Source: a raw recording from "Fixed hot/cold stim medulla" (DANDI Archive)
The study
The authors use two-photon calcium imaging in live larval zebrafish, while the water flowing past them is warmed and cooled, to ask how medulla neurons represent hot and cold.

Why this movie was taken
It is one of many optical planes recorded one after another, each with its own run of the temperature sequence; it was not chosen for what it shows and may be uneventful. The larva is 6 days post fertilisation, nac -/-; Elavl3-H2B:GCaMP6s. The indicator sits in neuronal nuclei: each small spot is a nucleus, brighter when its neuron is active. One grey panel, aimed at the medulla, may include neighbouring regions and be rotated or mirrored. The 171 frames span 0-1068 s, each a 6.3 s average, so faster changes are blurred; pixels are 0.893 µm. Contrast is fixed (gamma 0.75), with light smoothing and no motion or bleaching correction; focus can drift. Approximate temperatures: 24.7 °C at the start; cooling to 21.0 (47-88 s); stepwise warming to 30.5 (88-222 s); cooling from 343 s to 19.6 by 508 s; warming to 24.9 by 638 s and 29.9 by 694 s; cooling from 750 s to 20.3 by about 940 s; warming to 26 (994-1020 s).

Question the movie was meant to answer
Does the brightness of nuclei in this plane change with water temperature, and if so where and when?

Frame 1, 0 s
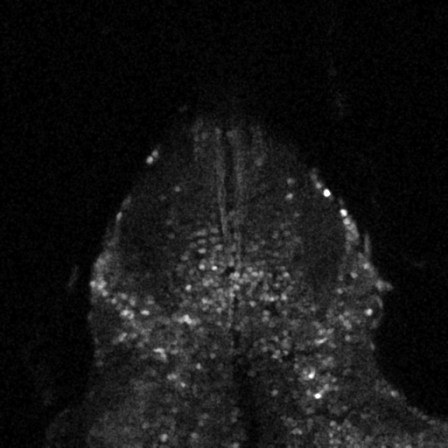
This is the hindbrain of a living 6-day zebrafish larva, probably the medulla with neighbouring tissue, though one plane does not settle the orientation. The neurons lie on both sides of a midline seam. Their nuclei carry H2B-tethered GCaMP6s, crowding into a medial cluster and flanking groups, while the darker lateral zones, with few nuclei, are probably neuropil, where axons and dendrites meet.

When a neuron fires, calcium enters through voltage-gated channels and spreads into the nucleus, where GCaMP6s binds it and brightens. Nuclear GCaMP6s rises and decays over seconds, so each frame reports recent average firing, not single spikes.

In larval zebrafish, other work shows that trigeminal and other somatosensory neurons carry heat information into the hindbrain, where circuits turn it into signals for temperature level or change and adjust swimming. Warming and cooling the water will test which neurons here follow heat, cold or the rate of change.

At about 24.7 °C, before the first cooling, nuclei differ widely in brightness: a few shine strongly in the flanking groups and along the outer edge, where some may be non-neuronal, while most are dim. That mix could reflect ongoing activity or uneven indicator expression. This frame is therefore the baseline, and only later changes can reveal thermal responses.

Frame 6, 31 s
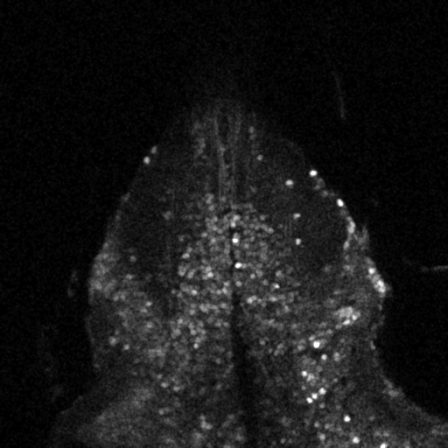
The thermal circuits have not been challenged yet: the water is still about 24.7 °C, so the changed pattern of nuclei cannot be a temperature response. Mostly over the first 19 s, the medial cluster seems to extend along the midline toward the tapered end of the brain, and a dark cleft opens between the two halves. Neurons do not migrate that far in seconds; the focal plane has shifted to a different depth, sampling other cells.

From 19 to 31 s the anatomy holds nearly still, so individual neurons can be followed. A nucleus beside the midline brightens strongly, and two isolated nuclei at the edge of the lateral neuropil brighten by 31 s while most neighbours change little. These neurons may be firing spontaneously, although slight residual drift could also bring them into focus. A lateral cluster stays bright, which could mean sustained firing or high indicator expression.

The settled cells at 19–31 s, not those at 0 s, are the better baseline for the coming cooling.

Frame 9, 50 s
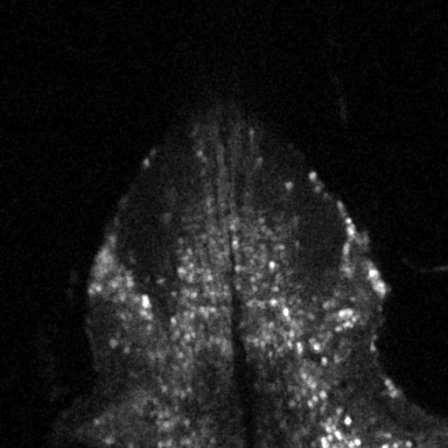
The neurons were fairly quiet until the cooling began, then the picture changed abruptly. The nucleus beside the midline that shone at 31 s is dim by 38 s, and the two at the neuropil edge fade by 44 s while the surrounding anatomy holds nearly still. This favours brief spontaneous firing, with calcium then being cleared, over drift.

At 50 s, within seconds of cooling onset, nuclei light up on both sides: a tight group bordering one lateral neuropil, a string lateral to the medial cluster on the other side, and many more in the flank farther from the tapered end. Cold-sensitive input could drive this, or a startle or swim attempt could recruit motor-related neurons.

However, the medial cluster loses its crisp front and midline streaks extend through it, so the tissue has also moved, bringing different cells into focus. Movement could itself be a response to cooling, but this one frame cannot separate new firing from newly sampled nuclei; persistence through the cold phase would help.

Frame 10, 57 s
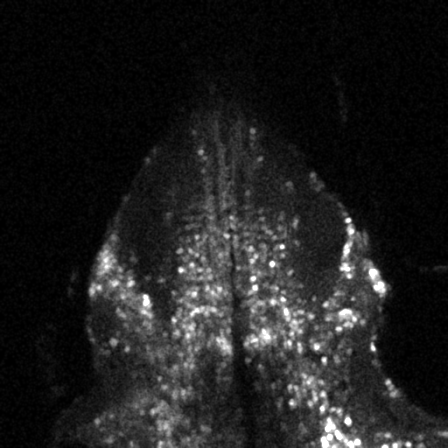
About ten seconds into the cooling, the hindbrain appears to fire as a whole: summed nuclear brightness is roughly three quarters above its level at 44 s. Two paired groups flanking the cleft, at the end of the medial cluster farther from the taper, go from a dim haze to some of the brightest nuclei here, and two nuclei beside the midline also light up. Their near-symmetry suggests shared input, possibly cold-driven excitation or a swim-related command.

Movement contributes. Nuclei throughout the medial cluster are crisper, so the tissue was probably moving during the 50 s average, and the midline streaks and rearranged flank nuclei show that it has not returned to its earlier depth. New cells entering the plane can explain which nuclei appear, but less easily a rise that spans both medial halves and both flanks while the dark neuropil gains far less.

The group bordering the lateral neuropil and the flank nuclei stay bright, so they were not a one-frame flash. Several outer-edge cells and one isolated neuropil nucleus dim, so brightening is not uniform.

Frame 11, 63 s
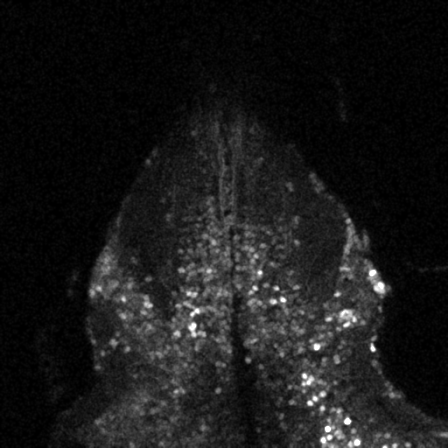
The paired groups flanking the cleft lose most of their brightness on both sides within one 6 s average, although the water is still cooling, and summed brightness across the brain falls by about 30%. These neurons probably fired a brief burst, more like a swim command or a response to cooling onset than a steady report of cold.

The tissue moves as the burst ends. The flank nuclei return to nearly the arrangement they had at 44 s, nuclei beside the midline toward the taper vanish, and beaded edge cells give way to a smoother line. A change of depth therefore helps decide which cells appear, but it accounts poorly for a rise and fall shared by the whole field. Brief displacement together with widespread firing is what a swim attempt or struggle would produce, though nothing here records the tail.

Some neurons outlast the burst. A small cluster in one medial half is now about twice as bright as before cooling while its neighbours dim, and a few nuclei in the opposite half, near the lateral neuropil, also stay bright. The group bordering the lateral neuropil and the compact flank group remain bright too, through firing or strong expression.

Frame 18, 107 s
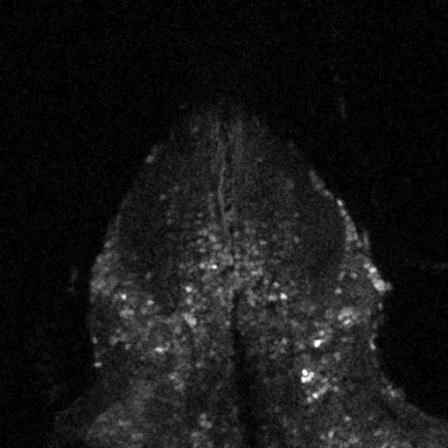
A small group of neurons in one medial half now gives the best candidate cold response so far. It is more than twice as bright as before the cooling, peaks at about 82–88 s when the water reaches its coldest, about 21 °C, and weakens from 94 s as warming begins. Three neurons in the opposite half follow almost the same course. Sustained cold-driven firing, with nuclear calcium then clearing over seconds, is plausible, although one cycle cannot exclude spontaneous activity.

The rise is better supported than the fall. From 69 to 88 s the midline borders, lateral neuropil and flank nuclei hold nearly still while these cells brighten. From 94 s, within seconds of the turn to warming, the plane begins to slide to another depth, and by 107 s the midline borders have changed shape and many nuclei blur or vanish together. The loss is therefore not evidence of heat-driven silencing.

The flank nuclei behave differently from these cells. Those farthest from the taper fade largely during cooling, after the burst, while a compact group nearer the lateral neuropil stays bright in cold and early warming, suggesting tonic firing or high expression.

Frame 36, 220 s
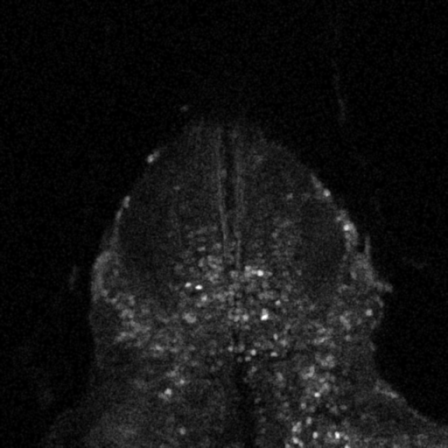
The best candidate heat response so far is a small set of medial neurons that brightens late in the warming. One nucleus beside the midline is inconspicuous at 163 s, modest at 182–195 s and among the brightest by 220 s. A neuron in the opposite half and one at the front of the medial cluster also stand out by 220 s, while their immediate neighbours change less, so nuclear calcium is probably rising. However, the first two are already bright at 214 s, when the final step to 30.5 °C has barely begun, so that step cannot have started their firing; the slower warming or a spontaneous burst remains possible.

The depth of the imaged cells follows the water. Two parallel midline borders appear at about 113–132, 157–195 and 214–220 s, during or just after each warming step, and a long open cleft at 138–151 s and 201–207 s, when warming pauses or slows. Thermal expansion of the mount or chamber probably moves the brain through the focal plane; repeated swimming would not need this timetable. The pattern near 107 s largely returns at 144 s, confirming that those vanishing nuclei had left focus. The compact flank group is brightest at the open-cleft depth, which weakens any inference about its firing.

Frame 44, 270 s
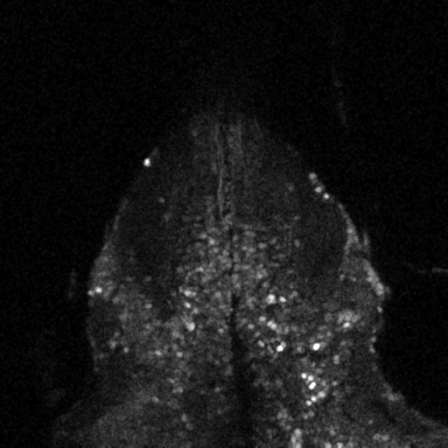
The candidate heat neurons do not stay active while the water remains near 30.5 °C. The nucleus beside the midline, the one at the front of the medial cluster and the one in the opposite half each lose about half their brightness by 226 s and are near baseline by 239 s, while the midline borders hold nearly still. These cells are not reporting sustained heat. They may have responded to warming and adapted, or simply fired spontaneously.

At 245 s, many neurons in the medial half away from the compact flank group brighten together, with only a few joining across the midline, and most fade by 251 s. With the water steady and the borders still in place, this is probably a brief one-sided burst, perhaps a turning command, though a slight tilt could contribute.

By 264 s, about 40 s after warming stopped, the open-cleft depth returns, and with it the bright compact flank group. This again fits a depth that relaxes once the water stops warming. Since that group is bright at this depth in both cold and heat, tonic firing or strong expression fits better than pure temperature coding. By 270 s a few neurons on its own side of the midline have also brightened.

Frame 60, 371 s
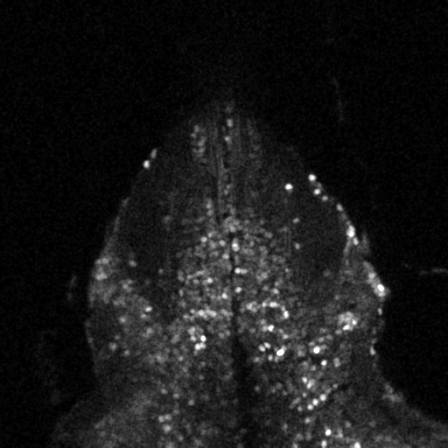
Cooling appears to recruit hindbrain neurons on both sides, and this is the clearest temperature-linked change so far. During the warm plateau, a medial group on the side of the compact flank group is active at 270–289 s and fades by 302 s, probably spontaneously, leaving the medial cells fairly quiet by 339 s. At 352 s, about 9 s into cooling, matching transverse rows light up across the midline, roughly half again to nearly twice as bright as before. By 371 s they remain bright, joined by paired groups beside the cleft and nuclei along the midline.

The brain slides slowly in depth through this interval, but between 345 and 352 s it changes no more than between other neighbouring frames, and the cleft and compact flank group stay recognisable without a matching gain. Rising nuclear calcium therefore explains the rows better than a whole-plane shift. The water is still warm, about 29 °C when the rows appear and 27 °C by 371 s, so these neurons more likely report falling temperature than cold itself, though swim-related firing remains possible.

The places of these rows also brightened through the first cooling, which suggests a repeated response, although the depth then was not quite the same.

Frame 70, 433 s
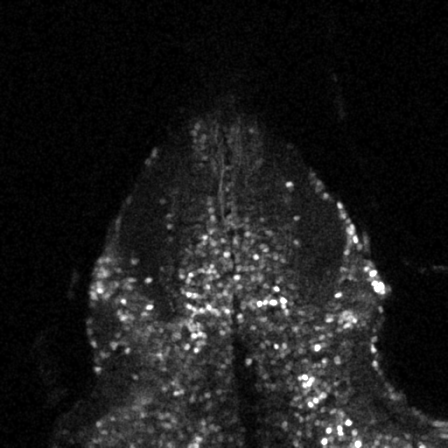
As cooling continues, the neurons recruited near its start split into two behaviours. The transverse rows on both sides of the midline not only stay lit but grow brighter, by about 40–50% from 371 to 433 s, as the water falls from about 27 to 21.5 °C. Repeated firing must keep nuclear calcium high for so long, since GCaMP6s would otherwise decay within seconds. This argues against a single swim burst or onset-only response. Because the rate of cooling is steady, the growing signal suggests that increasing cold adds to the drive from falling temperature.

The groups beside the cleft are less persistent. On the side with the compact flank group, they lose most of their brightness between 377 and 396 s while nearby flank nuclei stay bright, suggesting adaptation or a finished burst. Their counterparts fade less completely.

From about 402 s the plane drifts in depth, which complicates comparison: edge nuclei and the cleft change shape, and some of the rows' gain could be optical. Additional nuclei brighten at the lateral margin of the opposite medial half and in its flank by 415–433 s, including a cluster in the place of the cells active in the first cooling, so these may be later cold-recruited neurons.

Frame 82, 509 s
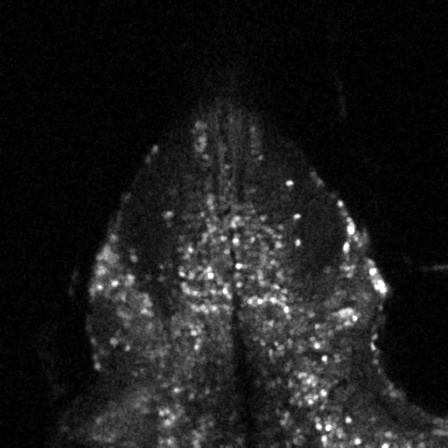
The transverse rows keep firing through the slow end of the cold ramp while other recruited neurons fall quiet. The row on the side with the compact flank group stays bright in place to 502 s, about 150 s after it lit up. Its counterpart also persists but loses nearly half its brightness between 433 and 502 s, most plainly near the cleft opening. Sustained input is the likelier cause, with calcium entry repeatedly replacing what the cells clear. Cooling has slowed greatly since 436 s, so the bright row's persistence at about 20 °C favours cold itself over the rate of cooling.

The group beside the cleft on the opposite side now follows its partner: several bright nuclei at 433 s dwindle to one or two by 471 s, and these cells probably adapt, although a slow focal drift could contribute.

At 509 s, as cooling ends near 19.6 °C, the brain brightens by about a sixth in one average. Nuclei near the taper and beside the midline light up, and the fading row partly recovers, while smeared flank nuclei show that the tissue moved within the average. The overall anatomy still matches 477 s well. Widespread firing with a brief displacement, perhaps a swim attempt, fits better than a simple change of depth.

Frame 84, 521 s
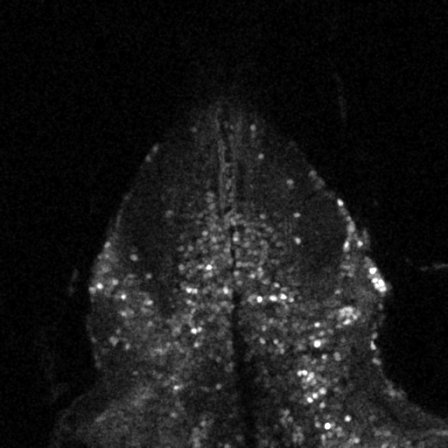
The widespread burst that began at 509 s ends as the water turns to warming. Summed brightness, still high at 515 s, falls by more than a fifth by 521 s, and nuclei near the taper and across the medial cluster dim together. Spent activity and calcium clearance probably explain much of this, since the level at 521 s is only slightly below that before the burst. The midline borders also sharpen as the plane starts to move, so some loss is optical.

Against that background the transverse rows differ. On the side of the compact flank group, three or four row neurons stay bright in place through 521 s, about 13 s after cooling stopped. The water is then about 1 °C above its coldest, so firing tied to cold level, rather than to falling temperature, would explain their persistence; slow nuclear calcium decay could also contribute. Across the midline, two short rows are distinct at 515 s, but by 521 s the one farther from the taper is faint and only a few cells of the other remain bright. That row was already weakening before the burst, so its loss need not mark the end of cooling.

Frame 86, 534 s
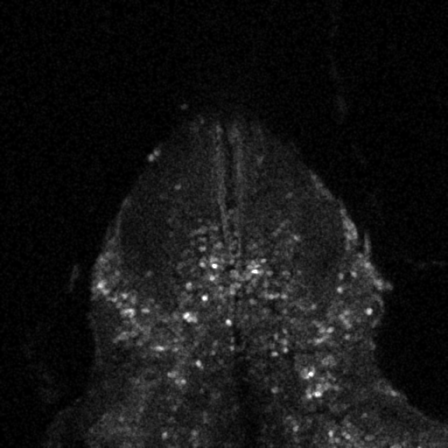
Warming has now been under way for about 26 s, and the water is probably near 21.6 °C. As in earlier warmings, the plane slides to the parallel-border depth, which hides the rows just when their response matters. By 528 s the transverse row beside the compact flank group has dimmed to two or three clear nuclei, and by 534 s only a faint short row remains nearby. These cells could be losing cold drive as calcium clears, but the parallel midline borders also extend deeper into the medial cluster, the cleft shortens, and the flank group loses its earlier pattern, so the change of depth explains much of the loss.

Small neuron groups on both sides of the midline, near the front of the medial cluster, stand out at 528 s and more strongly at 534 s, while many nuclei dim. The same places were markedly dimmer when this depth was in focus at 163–239 s, in water of about 27–30.5 °C. New focus alone is therefore an incomplete explanation, and raised firing is likely. It could reflect cold not yet gone, the turn to warming, or an after-effect of the recent widespread burst.

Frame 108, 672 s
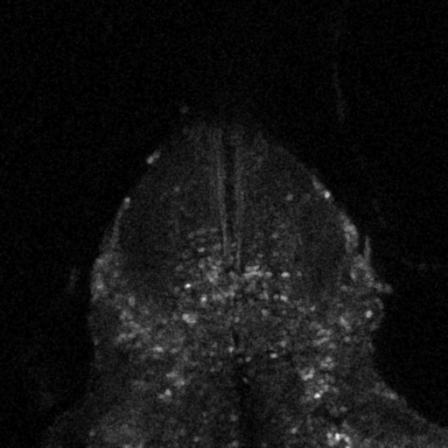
The neurons of the transverse rows are quiet once the water has warmed. The open-cleft depth is back at 603–641 s, a close match to 484–502 s, yet the row nuclei have only about a third to a half of their brightness then. The water is about 24.3–25 °C, values crossed at roughly 395–403 s in the last cooling ramp while the rows were bright. Temperature alone therefore explains them poorly; drive from falling temperature, or a response that depends on recent cooling, fits better.

At 546 s a set of medial neurons, including paired nuclei along the midline and clusters on both sides, flares for one average and fades by 553 s, while the depth hardly changes. This is probably a short spontaneous or motor burst. The paired front groups outlast it, staying well above their earlier level at this depth to 578 s, at about 22–24 °C. By 653–672 s, near 26–28 °C, they are back to that level, which argues against sustained heat coding.

One row-margin neuron near the lateral neuropil brightens progressively from 634 to 647 s, starting before the faster warming. A nucleus in its place was also bright at about 144–151 s, so it may fire intermittently. No broad heat recruitment is evident.

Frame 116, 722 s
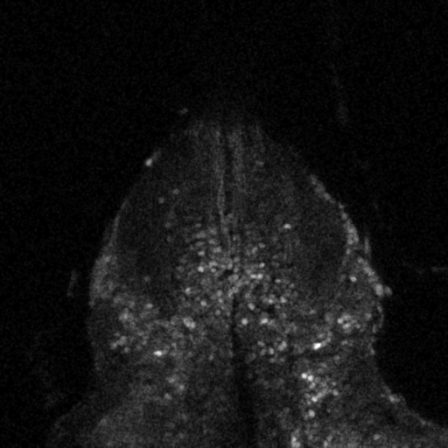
Most neurons that can be followed through the last warming step show no sustained heat response. The water reaches about 29.9 °C and holds there, yet the medial nuclei and paired front groups change little, no broad recruitment appears, and the brain is about as dim as it has been in this recording. At this depth, heat is therefore not driving a large lasting rise in nuclear calcium, though fast or weak responses could be missed. The plane is not fixed: it drifts gradually back from the parallel-border depth between 672 and 716 s, as the warming ends.

One medial nucleus just beyond the front group, on the side of the compact flank group, is faint at 672 s, clear at 678 s, bright at 697 s, weak at 704 s and clear again at 716 s. A nucleus in the same place flared at 214–220 s in warming water and at 546 s when the water was near 22.5 °C. This intermittent course suggests spontaneous or motor-related firing rather than heat-level coding.

By 722 s the drift brings the tissue partly toward the open-cleft depth. The cleft lengthens, the flank group regains distinct bright nuclei, and more medial nuclei appear. Many of these are probably newly sampled cells, so they are not evidence of delayed heat activation.

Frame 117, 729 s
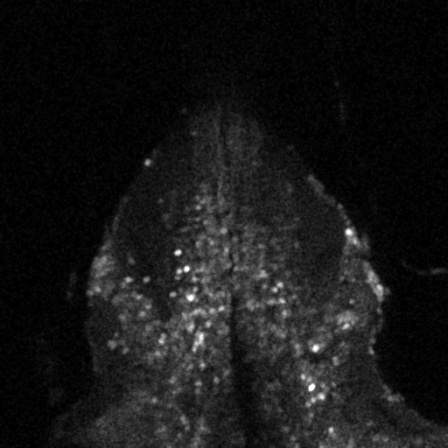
A sudden, mostly one-sided burst accompanies a jump of the tissue at steady heat, about 29.9 °C. Summed brightness rises by about a third over two averages, and the medial half away from the compact flank group gains much more than the other. Several nuclei along its neuropil edge shine, and a short transverse row lies beside the cleft with a weaker counterpart across it.

Movement contributes: the parallel midline borders give way to a wide, dark cleft and the medial cluster extends toward the taper, faster than the preceding drift. But the anatomy now best resembles that at 270–333 s, when the water was also hot and few of those edge neurons were this bright. New cells entering the plane are therefore not the whole explanation, and raised nuclear calcium is likely. The bias could reflect a turning command, and the jump a swim attempt, though nothing here records one; a tilt of the brain could also favour one side.

The rows resemble those seen during cooling, yet cooling is about 20 s away. If they are the same cells, falling temperature is not their only drive, and motor activity or prolonged heat could also recruit them. Their identity remains uncertain.

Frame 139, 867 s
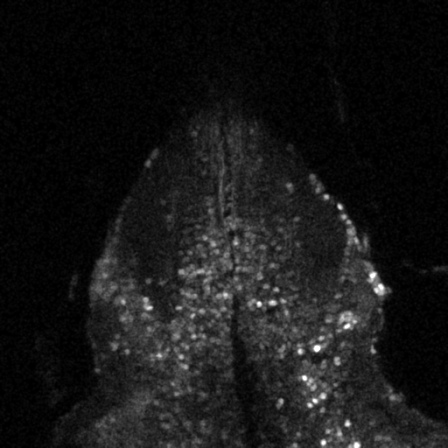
Cooling again coincides with firing in a short transverse row beside the cleft, on the side of the compact flank group. The row is weak at 754 s, about 4 s into cooling. One nucleus brightens by 773 s, several are distinct by 798–823 s, and two or three stand out at 867 s, when the water is near 25 °C. Its similar position to the row in the earlier ramp supports a response to cooling. However, its presence at 729 s, before cooling, means other inputs may recruit it too.

The response is weaker and narrower this time. At nearly the same depth and at 26–28 °C, both rows had been about one and a half times as bright at 352–400 s. The water then fell at about 5.4 °C per minute, against about 3 to 829 s and less than 2 afterwards, so sensitivity to the rate of cooling is a likely reason, though habituation could contribute. Across the midline only a faint row and one brighter nucleus appear, the latter lost by 867 s, perhaps through drift.

The neuropil-edge neurons bright at 729 s are dim by 754 s, fitting a brief burst. The plane drifts slowly in depth with the cooling, so newly visible flank nuclei are not evidence of cold recruitment.

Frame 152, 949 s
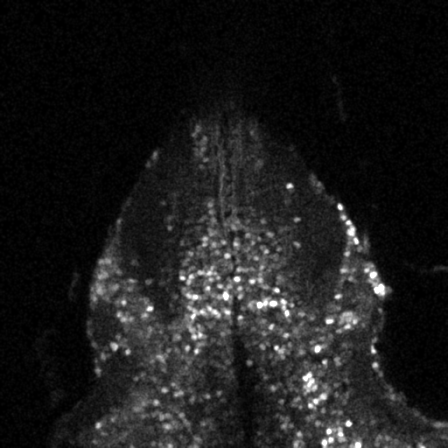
Neurons on both sides of the midline become strongly active as the water approaches its coldest, about 20.3 °C. Across from the compact flank group, a small lateral set brightens by 892–905 s. By 924 s a transverse row links it toward the cleft, and by 949 s several rows and midline nuclei shine. The row on the flank-group side is down to three clear nuclei around 892–905 s, then nearly doubles by 923 s, as the water passes through about 23–22 °C.

The cleft stays in place, and the anatomy at 942–949 s closely matches that at 408–433 s, when the same rows were bright in the previous ramp. Rising nuclear calcium is therefore the likelier cause. The compact flank group also brightens by about 30%, less than the rows, so part of the gain may be shared across the field. Nuclei near the taper and sharper edge cells join in, through focus or firing.

The rows across the midline that were faint at 867 s were therefore late, not absent. Cooling has quickened since 887 s, but the water is also colder, so late recruitment revives a role for cold level, perhaps combined with falling temperature. Activity is still high about 9 s after cooling ends, but slow calcium clearance could explain that; persistence through the cold hold would favour cold level.

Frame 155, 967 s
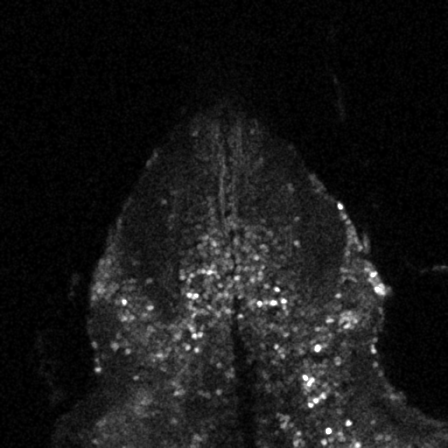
A core of row neurons keeps firing while the water holds near 20.3 °C, about 27 s after cooling ended. On the side of the compact flank group, three nuclei in a line stay bright in place through 967 s, as do a pair and a short front row across the midline. Nuclear GCaMP6s should have decayed noticeably by now, so sustained drive from cold level is plausible for these cells. Their places also held bright nuclei at the end of the first cooling, at a similar depth. Purely falling-temperature drive, which I favoured at 672 s, now looks too narrow, although a slow after-response remains possible.

Many other neurons lose brightness, mostly between 955 and 961 s, and the brain as a whole dims by nearly a quarter by 967 s. The row nearest the cleft opening across the midline breaks up, and nuclei beside the midline, near the taper and in the lateral neuropil fade together. The cleft and flank group hold their places and the depth barely changes, so this is mainly a fall in nuclear calcium. These cells may have followed the cooling itself or adapted, or they may have joined a brief, widespread burst that ended here.

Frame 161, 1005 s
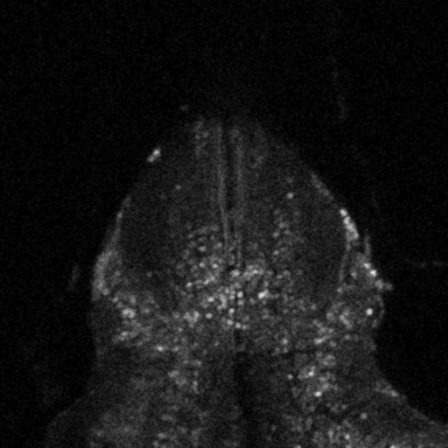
A row of neurons keeps firing through the cold hold. On the side of the compact flank group, the same three nuclei stay lit in place to 993 s, dimmer by then, about 53 s after cooling ended. GCaMP6s decay alone should not last that long, which strengthens sustained cold drive for these cells, with some adaptation.

A brief burst rides on top. At 980 s the row nearest the cleft opening across the midline relights, the persistent row lengthens and isolated neurons at the neuropil edge flare; most of this fades by 993 s. At steady temperature, a swim-related command or spontaneous activity is likelier, though edge cells brighten too, so focus adds to it. The relit row shows that its loss at 961 s was not simply the end of cooling.

Warming has just begun at 999 s, when the row is a longer string of dimmer nuclei. By 1005 s the parallel midline borders return, so the rows' disappearance reflects changed depth and cannot show silencing by warming.

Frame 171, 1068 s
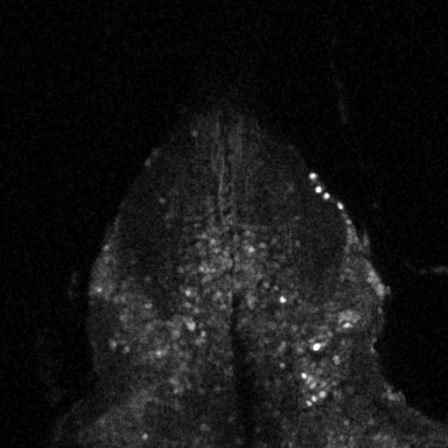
The row neurons that fired through cooling and the cold hold are now quiet. When the open-cleft depth returns by 1049 s, with the water settled near 26 °C, most row nuclei have less than half the brightness they had at a similar depth in the cold, and no bright rows reappear through 1068 s. The same quiet followed the previous warming, so loss of cold or cooling drive is the likeliest cause. The moment of silencing was hidden by movement of the plane, which again followed the warming. One exception is a single nucleus at the lateral margin of the row on the flank-group side, bright throughout 1049–1068 s; a nucleus there was also bright at 144–151 and 641–647 s.

Warming recruits little else that can be followed. At the parallel-border depth, one medial nucleus opposite the flank group is dim at 1005 s but bright from 1018 to 1042 s. A nucleus in that place was also bright at this depth at 119–126, 170–182 and 653–672 s, but not at 553–578 s, making it a candidate warm response that does not repeat every time. Midline neurons brighten at 1024 s and dim by 1037 s, probably a brief burst.

Overall, this plane links temperature most convincingly to medial rows during cooling and cold, with no broad, sustained heat response.

